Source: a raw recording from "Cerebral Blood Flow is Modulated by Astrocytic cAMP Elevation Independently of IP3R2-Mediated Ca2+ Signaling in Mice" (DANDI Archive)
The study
The authors ask whether a rise in cAMP in astrocytes, which wrap brain blood vessels, changes vessel diameter, and whether that needs calcium release through the IP3 receptor type 2 (IP3R2). Mouse cortical astrocytes express bPAC, a bacterial enzyme that makes cAMP under blue light.

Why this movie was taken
It is one of many recordings comparing IP3R2 knockout and wild-type mice; it was not chosen for what it shows and may be uneventful. An awake female knockout, 14 weeks, is filmed over somatosensory cortex with a one-photon macroscope. Astrocytic Pink Flamindo brightens as cAMP rises; vessels are dark and single cells are not resolved. Left: fluorescence, fixed contrast. Right: smoothed brightness change from the first 18 s (mid-grey none, white brighter, black dimmer; -12% to +12%). Blue light is on from 18.9 to 19.9 s; the even flash then is light leaking into the camera. The excerpt runs 0 to 119.2 s, 150 frames, each averaging four raw frames (about 0.8 s). Motion and bleaching are uncorrected; blood volume, movement and bleaching also alter brightness. Scale is not recorded; the view may be rotated or mirrored.

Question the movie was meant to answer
Does brightness in the astrocyte cAMP channel or in the vessels change after the blue-light pulse in a mouse lacking IP3R2, and if so where, when and in which direction?

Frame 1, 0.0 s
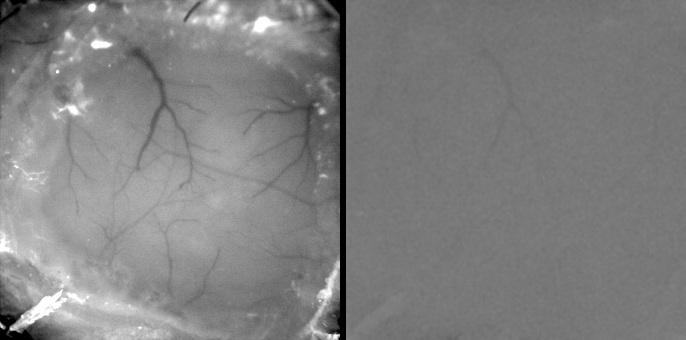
Astrocytes fill the cortex beneath this window, and their endfeet wrap nearly all of its blood vessels, so a signal inside them can reach the smooth muscle and pericytes that set vessel diameter. Pink Flamindo in these cells makes the tissue glow, while surface vessels stand out as dark branching trees because blood carries no sensor and haemoglobin absorbs light; arteries and veins cannot be told apart by shape alone here. The coming blue pulse should activate bPAC, which converts ATP to cAMP; phosphodiesterases then break the cAMP down. Astrocytes normally release much of their stored calcium through IP3R2, so its loss in this mouse tests whether cAMP can affect vessels without that route. Each brightness reading mixes two things: sensor brightening with cAMP, and dimming when more blood absorbs the light.

At present the cortex is at rest, before any stimulation. The tissue sits close to its own 18 s average, with no patch of raised cAMP. Only the large forked vessel and its two daughters are slightly darker than average, which could mean a little more blood in them at this instant, as vessel tone drifts in an awake animal, or a small brain shift; one frame cannot separate these.

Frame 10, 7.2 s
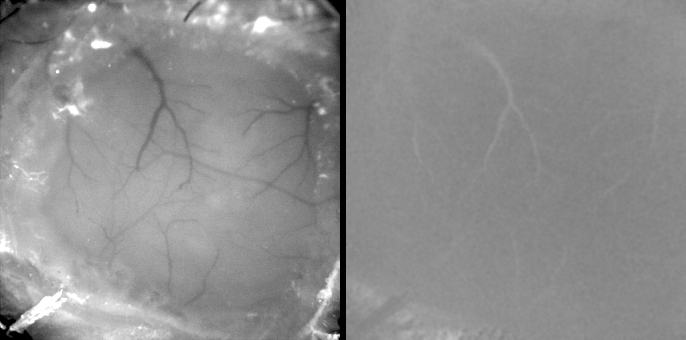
The cortical vessels are changing their blood content spontaneously, before any blue light has reached bPAC. The tissue and several vessels, including a slender oblique branch below the large fork, dim slightly near 4.8 s and then brighten. By 7.2 s the forked vessel, its daughters and other surface trees stand out as pale lines, brighter than the parenchyma, which has itself risen a little. Less haemoglobin in the light path would do this, so blood volume has probably fallen briefly as vessel tone shifts with arousal or movement in this awake mouse.

The slender branch reaches its full pallor at 6.4 s, one frame before the fork, and then holds roughly level while the fork pales further. This may be arteriolar tone changing before draining veins follow, though their identities are unproven. The brain does slide sideways here, but by no more than about 2% of the trunk's width, which is too little to pale vessels along their length. A cAMP rise need not be invoked; this is the baseline fluctuation any later response must exceed.

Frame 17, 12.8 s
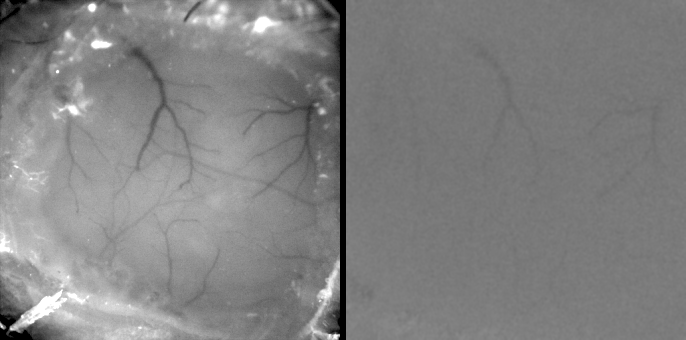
The cortex has swung from low to high blood content, still with no blue light delivered. The pale forked vessel and its daughters fade back over about 3 s and match their average by 11.2 s. By 12.0 s they have turned darker than average and the parenchyma has dimmed with them, as expected if vessels relax and more haemoglobin absorbs the light. A fall in cAMP could also dim the tissue, but it would not by itself pick out the vessels.

The slender oblique branch below the fork darkens clearly at 12.0 s and has nearly faded by 12.8 s, while the fork stays dark and the tree at the opposite side of the window becomes darker. This branch also changed first in the earlier swing, which strengthens the idea that it is an arteriole and the larger trees drain later. The dips near 4.8 and 12 s are about 7 s apart, within the 0.05 to 0.25 Hz range studied as vasomotion in awake mice (PMC12361817), though two dips do not establish a rhythm.

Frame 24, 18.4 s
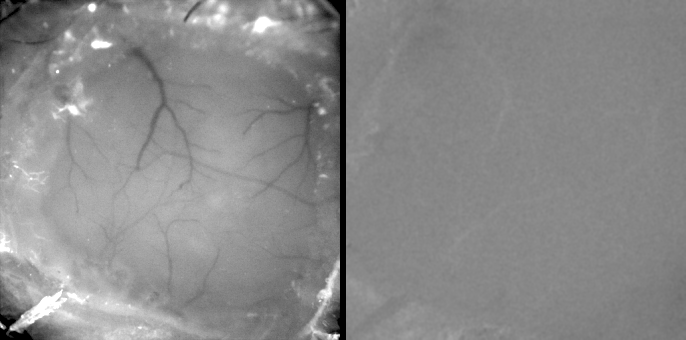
The cortical vessels pass through another, weaker swing and reach the pulse slightly low in blood. The dark fork and opposite tree are back at their averages by 13.6 s. The slender oblique branch then darkens faintly at 14.4 s and the fork one frame later, at 15.2 s. The branch pales by 17.6 s, and the fork, mainly its trunk and one daughter, follows at 18.4 s as the parenchyma brightens slightly. The branch leads both times, which adds support for an arteriole feeding tissue that the fork drains. Dips near 4.8, 12 and 14.4–15.2 s are unevenly spaced, so they weaken the case for a regular vasomotion rhythm.

From 16.8 s, tissue at the window margin shows paired bright and dark texture, but the vessel pattern has hardly moved, so a brain shift does not explain these swings. The margin change is not a cAMP pattern either. Vessels that are already paling before the pulse mean that further paling just afterwards could not be credited to bPAC alone.

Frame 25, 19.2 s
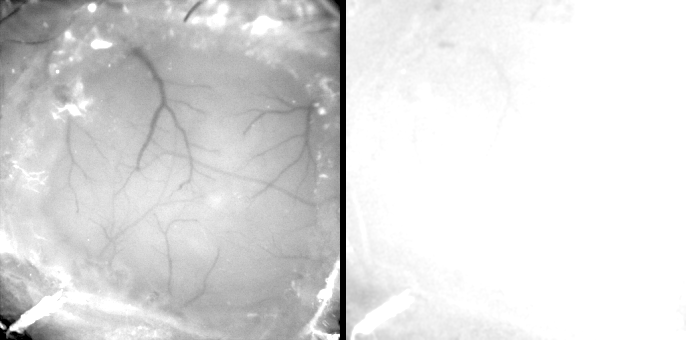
Blue light is now reaching the cortex, and it should be switching on bPAC in the astrocytes, although this frame cannot show the enzyme or its product. Light absorbed by bPAC's flavin-binding domain changes its shape and speeds conversion of ATP to cAMP. In other work the enzyme stays active for several seconds or more after light ends, so cAMP could keep building beyond this one-second pulse.

The whole field brightens within one frame, including the bone and debris at the margin, which is the leaked light and not Pink Flamindo reporting cAMP. The parenchyma saturates the change map. The forked trunk remains faintly visible because it gains proportionally less, probably because haemoglobin absorbs blue light strongly, so this does not show dilation. Neither vessel tone nor cAMP can be judged until the light goes off.

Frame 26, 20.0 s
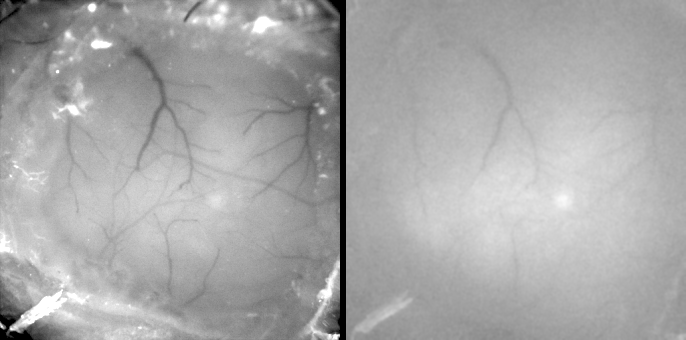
The cortex is coming out of the blue pulse, and astrocytic bPAC, if activated, should still be making cAMP. The flash has mostly gone, but the parenchyma has not returned to baseline: a broad, graded brightening remains, strongest in the central and lower cortex with one small brighter focus. Pink Flamindo could already be reporting cAMP here, with the gradient set by illumination or by bPAC and sensor expression. However, the sensor-free debris at the margin is also still brighter than its baseline, so this frame probably averages in the last of the leaked light. Any early cAMP signal cannot be separated from it yet. Light leakage should vanish by the next frame, whereas cAMP should persist or grow.

The forked vessel, its daughters and other surface trees stand out as darker than the brightened tissue, but near their own baseline. Vessels lack sensor and haemoglobin absorbs light, so they would gain less even without dilating; no diameter change is evident.

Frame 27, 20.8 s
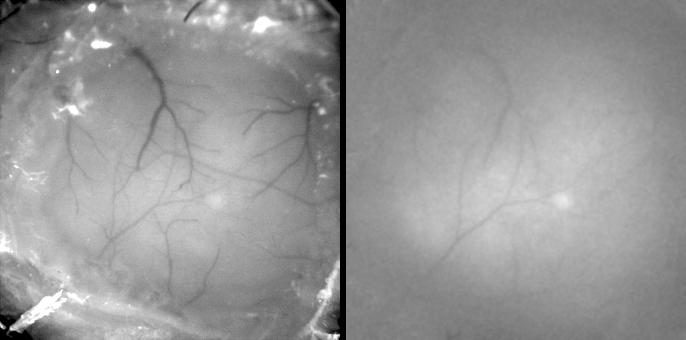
The cortex now shows two responses that outlast the pulse: a rise in the astrocytic cAMP channel and a selective change in one set of vessels. Debris at the margin has returned to baseline while the central and lower parenchyma stays bright, so leaked light no longer explains the glow. Pink Flamindo is probably reporting cAMP made by bPAC. Blue light can briefly brighten mApple-based sensors directly (PMC11095934), though it did little to Pink Flamindo alone in cultured cells (PMC5544736); the later time course will help separate these.

The slender oblique branch, its arm toward the bright focus and its ascending branches have darkened within one frame. In the fluorescence the branch is about 3.6% darker than the tissue beside it, against 2.3% at rest, without resolvable broadening. This fits arteriolar dilation bringing in more blood, although a sensor-free vessel in glowing tissue darkens slightly anyway. The fork does not darken with it, so a shift or global dimming is unlikely, and the branch's identity as an arteriole gains support. Loss of IP3R2 has not prevented this early change, but blue light alone can dilate arterioles (PMC5290324), arousal could contribute, and cAMP is not yet shown to be the cause.

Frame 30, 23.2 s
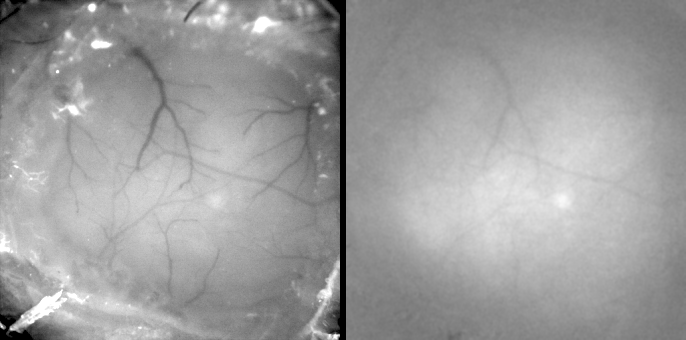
The astrocytic cAMP signal keeps building more than 3 s after the blue light ended, while the first vascular response fades. After little gain at 21.6 s, the parenchyma brightens through 23.2 s and the glow spreads toward both sides of the central cortex. Continued growth fits cAMP accumulating from still-active bPAC better than direct photoactivation of the sensor, which should peak with the light. Blood leaving the tissue may add to the later brightening.

The slender oblique branch stays dark at 21.6 s, then fades almost into the tissue by 23.2 s. The fork and opposite tree darken at 21.6–22.4 s and then weaken, consistent with venous drainage following arteriolar dilation. A long vessel crossing beneath the fork's daughters toward the opposite tree appears at 22.4 s and sharpens at 23.2 s, also looking darker in the fluorescence; it is possibly another artery dilating later. Vessels therefore do not simply track cAMP: these short, staggered changes resemble the earlier spontaneous swings, so their link to bPAC remains unproven.

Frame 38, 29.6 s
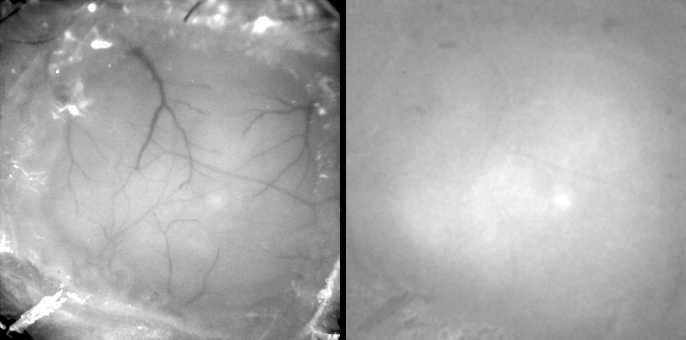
The astrocytic cAMP signal levels off within about 5 s of the light, and the later brightening comes largely from blood leaving. The glow looks brighter and wider by 29.6 s, mostly after 26.4 s, but the central cortex has exceeded its surroundings by a nearly constant 6% since about 24 s, so centre and periphery are brightening together. A signal that holds for 10 s after the light still weakens brief sensor photoactivation as the main cause. bPAC activity decays with a time constant near 10 s in other cells (PMC8522238), so it could still be matching phosphodiesterases; a sensor near saturation would also look flat.

The slender oblique branch darkens again at 25.6 s and has largely faded at 26.4 s, when the fork and opposite tree are still dark; these weaken by 27.2 s. A weaker repeat, branch at 28.0 s and fork at 28.8 s, follows. The branch-first order matches that seen before the pulse, so these are probably spontaneous swings.

By 29.6 s the branch and fork nearly merge with the tissue, so no clear sustained dilation accompanies high cAMP. The crossing vessel stays slightly dark, as a sensor-free vessel in brighter tissue would.

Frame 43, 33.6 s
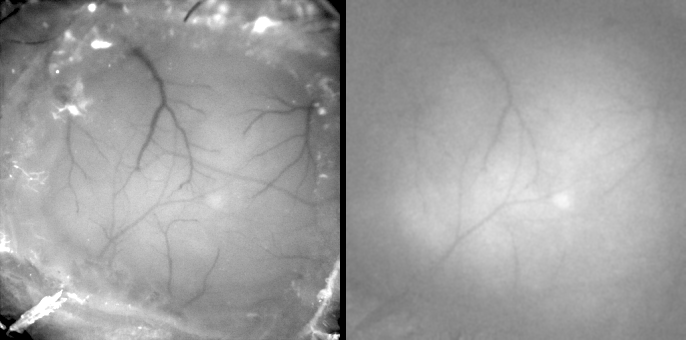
The cortex is refilling with blood while the astrocytic cAMP signal stays high. The glow looks strongest at 30.4 s, when the fork's trunk is slightly paler than the tissue beside it, but the periphery brightens just as much and the central excess does not rise. This maximum is therefore a moment of low blood volume on top of a steady cAMP signal. The parenchyma then dims over about 3 s, even toward the window margins, with the central excess unchanged. Added haemoglobin explains this spread and speed; phosphodiesterases show no net clearance yet.

One of the fork's daughters darkens faintly at 32.0 s and the whole fork by 32.8 s. The slender oblique branch is only faintly dark then, but by 33.6 s it has darkened sharply with its arm and ascending branches, as in a dilating arteriole filling with blood. Its first darkening does not lead the fork this time, so one swing alone cannot identify the vessels, although the fork is still filling at 33.6 s. The dilation is as strong as at 20.8 s, but comes almost 14 s after the light, so it could be spontaneous or a delayed effect of cAMP.

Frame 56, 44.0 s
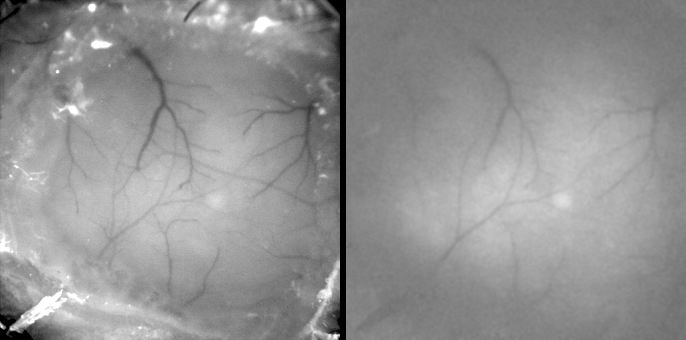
The astrocytic cAMP signal holds until about 41 s, more than 20 s after the light, while blood content swings around it. The fork and opposite tree are darkest at 34.4 s, one frame after the slender branch, which has already mostly emptied. The parenchymal glow regains brightness by 35.2 s, so the dimming at 33.6 s was reversible added blood, not phosphodiesterases clearing cAMP. A plateau this long means synthesis and breakdown nearly balance, breakdown is slow, or the sensor is near saturation.

The long crossing vessel darkens briefly at 35.2 s. The slender oblique branch refills weakly at 36.8–37.6 s, with a faint fork, and then most vessels merge with the tissue from about 39 to 41.6 s. High signal without clear dilation argues against cAMP simply setting vessel diameter here.

At 43.2 s the slender branch with its arm and ascending branches, the fork and the opposite tree all darken within one frame, deepen slightly by 44.0 s, and the parenchyma dims out to the margins. This widespread refilling fits arteriolar dilation, perhaps with arousal; a delayed cAMP effect remains possible. The central excess is also about a tenth below its plateau by now, which may be the first cAMP clearance.

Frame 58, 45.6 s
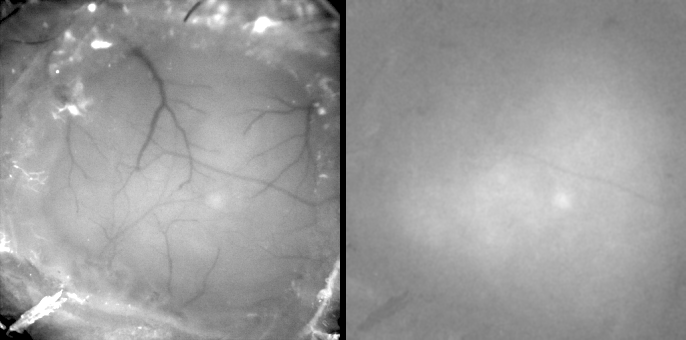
The cortex empties again within about 1.6 s, while most of the astrocytic cAMP signal persists. The slender oblique branch, its arm and ascending branches have almost vanished by 44.8 s. The fork and opposite tree are still dark then and merge with the tissue by 45.6 s. Tissue on the fork's outer side dims further at 44.8 s before recovering. This order fits blood passing from constricting arterioles through the tissue into draining veins. The parenchyma then brightens as a whole, supporting added blood as the main cause of the dip at 44.0 s.

The long crossing vessel instead darkens faintly at 44.8 s and clearly by 45.6 s, when it is also darker in the fluorescence. It did the same as the branch faded near 23 and 35 s, about 2 s after the branch's darkening. A change of focus would push both vessels the same way, so this is more likely a second vascular territory dilating out of step, or a vessel that fills late. With cAMP high throughout, such opposite changes point to local vascular tone and transit of blood, not a uniform cAMP effect.

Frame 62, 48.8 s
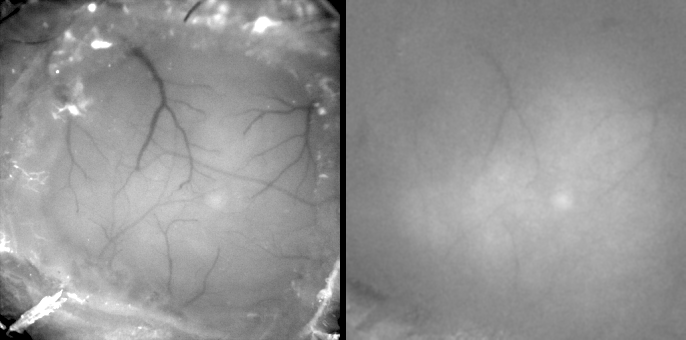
The cortex refills with blood over the last 1.6 s while the astrocytic cAMP signal begins a slow decline. The parenchymal glow is strongest at 46.4 s, then dims broadly by 48.8 s as surface vessels darken, which fits added haemoglobin. Beneath these swings, the central excess over the surroundings has slipped by about a fifth from its plateau. Added blood would dim both regions, so phosphodiesterases are probably now outpacing bPAC.

The slender oblique branch darkens faintly at 46.4 s, nearly disappears at 47.2 s, returns clearly with its arm at 48.0 s and is fading by 48.8 s. The fork darkens at 47.2 s and is darkest at 48.8 s, when the opposite tree also darkens. Branch-first filling is compatible with arterioles feeding veins, but these reversals are very quick for arteriolar smooth muscle; pulsation from breathing or heartbeat, too fast to be sampled properly here, may contribute.

Meanwhile the long crossing vessel returns toward the tissue, out of step with the others. The vessel pattern hardly moves, so the changes along the vessels are not brain shift. No sustained dilation accompanies the high cAMP.

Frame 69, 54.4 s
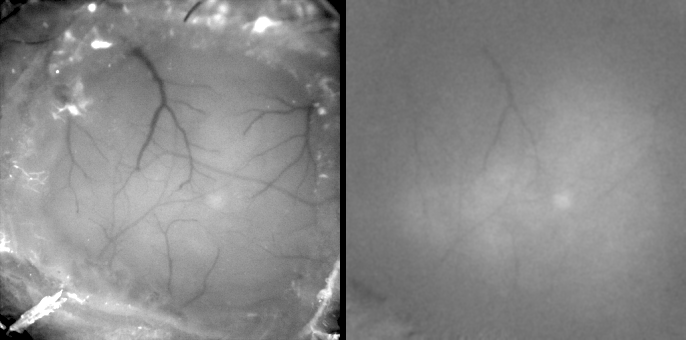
The astrocytic cAMP signal is falling about 35 s after the light, as the cortex empties briefly and then refills with blood. By 54.4 s the central excess over the surroundings has dropped by nearly a third from its plateau. Added haemoglobin or even bleaching would lower both regions, so phosphodiesterases clearing cAMP best explain this part.

The fork and opposite tree fade by 49.6 s. The slender oblique branch darkens faintly at 50.4 s, before the fork returns at 51.2 s, and again at 52.0 s before the fork strengthens at 52.8 s. By 54.4 s, branch and fork are both dark, as is the small tree on the fork's outer side, while the opposite tree stays faint. This one-frame delay, repeated twice, fits arteriolar filling followed by venous filling, although alternations every 1.6 s are too quick to be ordinary vasomotion and may include undersampled breathing or heartbeat.

The parenchyma dims with the last refilling, and tissue around the fork falls below its baseline, so added blood, perhaps with gradual bleaching, adds to the cAMP decline. The vessel changes remain fluctuations, not sustained dilation.

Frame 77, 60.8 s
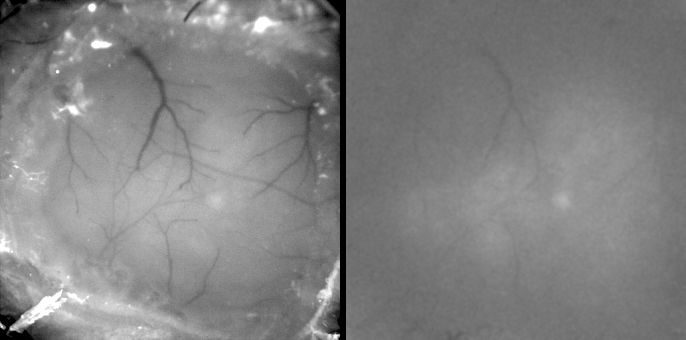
The astrocytic cAMP signal has lost about half its strength by 41 s after the light. The central excess over the surroundings falls steadily through this interval, where blood content only swings up and down, so phosphodiesterases are probably well ahead of any bPAC still active. Uniform bleaching would not shrink the difference this much, though it may add to the general dimming.

As the slender oblique branch fades by 55.2 s, the tissue around the glow brightens slightly, as expected when blood leaves. At 58.4 s the fork has almost merged with the tissue. The slender branch then darkens clearly along its length at 59.2 s, with its arm, and the fork and its daughters follow, reaching their darkest at 60.0 s as the parenchyma dims broadly. By 60.8 s the branch is weaker while the fork and the small tree below it stay dark. This again fits an arteriole dilating before the larger, probably venous, vessels fill. The fork also sharpens at 56.8 s, one frame after the branch darkens, and nearly vanishes by 58.4 s. There is still no sustained dilation accompanying the cAMP signal.

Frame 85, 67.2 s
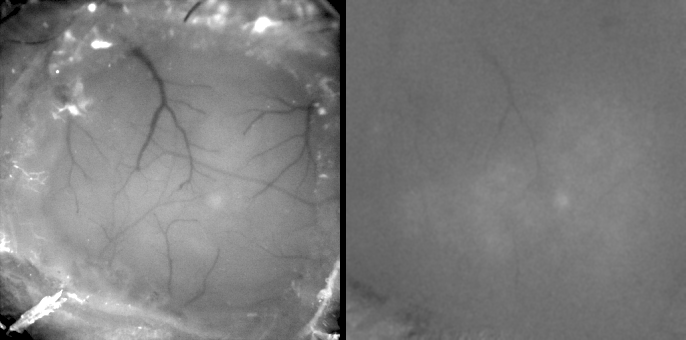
The astrocytic cAMP signal keeps declining and is down to about a third of its plateau by 47 s after the light. The parenchymal glow no longer regains its earlier strength: even at 63.2 and 66.4 s, when the fork nearly merges with the tissue, it is far weaker than in the similarly vessel-poor state near 41 s. By 67.2 s the bright focus is also duller. This fits phosphodiesterases outpacing bPAC as the enzyme relaxes in the dark. Tissue around the fork lies below baseline, so bleaching or added blood contributes to absolute brightness, but the shrinking difference between centre and surroundings shows that the glow itself is being lost.

The slender oblique branch darkens faintly at 64.0 s and clearly, with its arm, at 66.4 s; it is gone by 67.2 s, when the fork and its daughters darken and the parenchyma dims. In between, at 65.6 s, the fork turns paler than the tissue. That is again compatible with arteriolar filling passing into veins within a second. No dilation is sustained.

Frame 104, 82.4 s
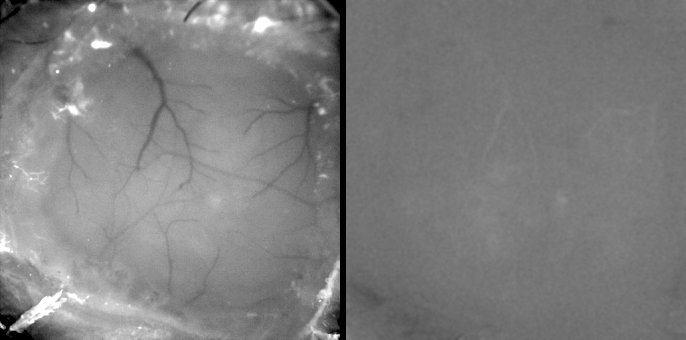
Astrocytes are now losing most of what remains of their cAMP signal, with phosphodiesterases probably outpacing bPAC as the enzyme relaxes in the dark. The broad glow is weak but clear at 69.6 s, weaker by 72.0–75.2 s and only a faint patch by 82.4 s, about 63 s after the light. Over this stretch the central excess halves roughly every 11 s, to about an eighth of its plateau. At 82.4 s the fork's daughters and the opposite tree are paler than the tissue, suggesting low blood content, which should have strengthened the glow. Added blood therefore cannot easily explain its loss. The centre also fades toward its surroundings, which uniform bleaching alone would not do, although bleaching probably contributes to the tissue lying below baseline. The small bright focus outlasts the glow but is dimmer.

The vessels still fluctuate: the fork is dark at 72.0 s, nearly gone at 75.2 s as the slender branch faintly darkens, and dark again at 80.0 s. At 77.6 s one daughter shows paired pale and dark edges from a very slight sideways shift, too small to cause the darkening along whole vessels. No sustained dilation or constriction tracks the cAMP decline.

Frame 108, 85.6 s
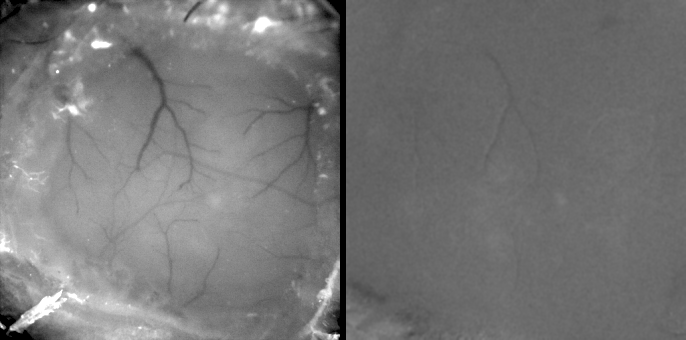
Little of the astrocytic cAMP signal remains 66 s after the light, and the cortex ends this interval dimmer as blood content rises. The faint central patch and small focus persist through 84.8 s, at roughly a tenth of the plateau, so clearance is nearly complete. By 85.6 s the parenchyma has dimmed across the window within one frame. That is too broad and quick for phosphodiesterases, and the focus still stands out.

The fork darkens faintly at 83.2 s, its daughters pale again at 84.0 s, and the whole fork darkens clearly at 85.6 s as the opposite tree's paleness fades. The slender oblique branch and its arm darken very slightly at 84.8 s, one frame earlier, so a small arteriolar filling followed by refilling of these probable veins could explain the last step. At both dark moments one daughter has a pale edge beside a dark one, the mark of a slight sideways shift, but the overall darkening and the simultaneous dimming of the tissue are too large for that shift. The slender branch shows no strong dilation.

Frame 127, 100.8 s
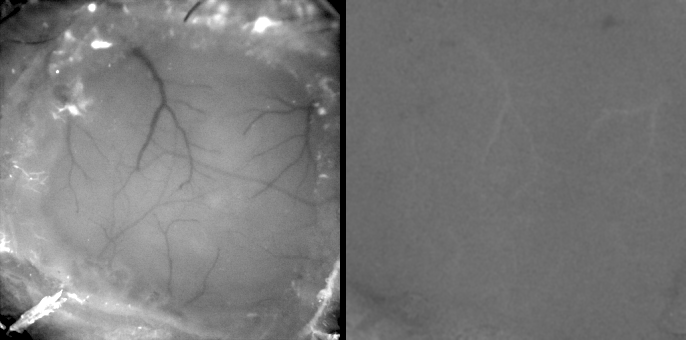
The astrocytes have now lost the last regional cAMP signal visible here, about 81 s after the light. The faint central patch and small focus are still present at 88.0 s, fade over the next several seconds, and by 100.8 s the centre matches its surroundings. This fits phosphodiesterases finishing clearance once bPAC has relaxed. The tissue remains evenly below baseline, more likely from bleaching than from cAMP falling below its resting level, although added blood could contribute.

The vessels keep fluctuating without a lasting dilation. At 95.2–96.0 s the fork, its daughters, the opposite tree and the vessels below pale as the parenchyma brightens, as expected when blood content falls. The fork darkens faintly as the tissue dims at 98.4 s, then pales again by 100.0–100.8 s. One branch of the opposite tree is pale in every frame here, the culmination of a slow drift that began before this interval, possibly modest narrowing. Sensor bleaching may also dim tissue proportionally more than sensor-free vessels, but the fork's trunk shows little such drift, so uniform bleaching is not the whole explanation.

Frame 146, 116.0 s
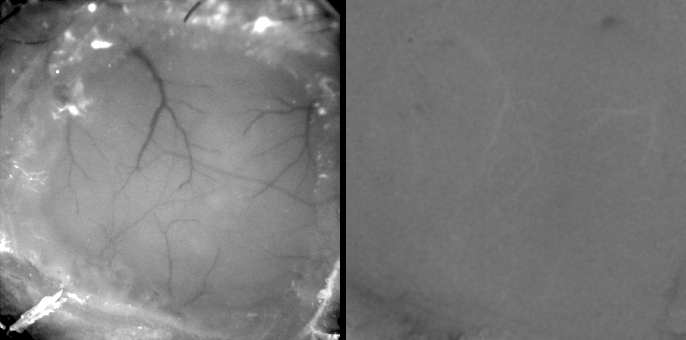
Astrocytic cAMP shows no further regional change, with no central glow visible nearly 100 s after the light, while the cortical vessels go through one more clear swing. The fork and several other surface vessels pale further by 103.2 s as the parenchyma brightens slightly, consistent with less blood in the light path. The slender oblique branch then darkens along its length at 104.8 s, while the fork is still at its average. By 105.6 s the tissue has dimmed across the window, the fork is faintly dark and the opposite tree has lost its paleness. This fits brief arteriolar dilation followed by filling of the tissue and larger vessels, probably spontaneous. The swing has reversed by 108.0–108.8 s, and only weak paling of fork and opposite tree remains at 116.0 s.

The branch can therefore darken, and lead the fork, with no visible cAMP signal. This darkening is well under half as deep as the one just after the pulse, so it shows that such swings do not require cAMP without proving that the earlier one was unrelated to it. The lasting pallor could be slight narrowing, but tissue still below baseline keeps unequal bleaching as possible.

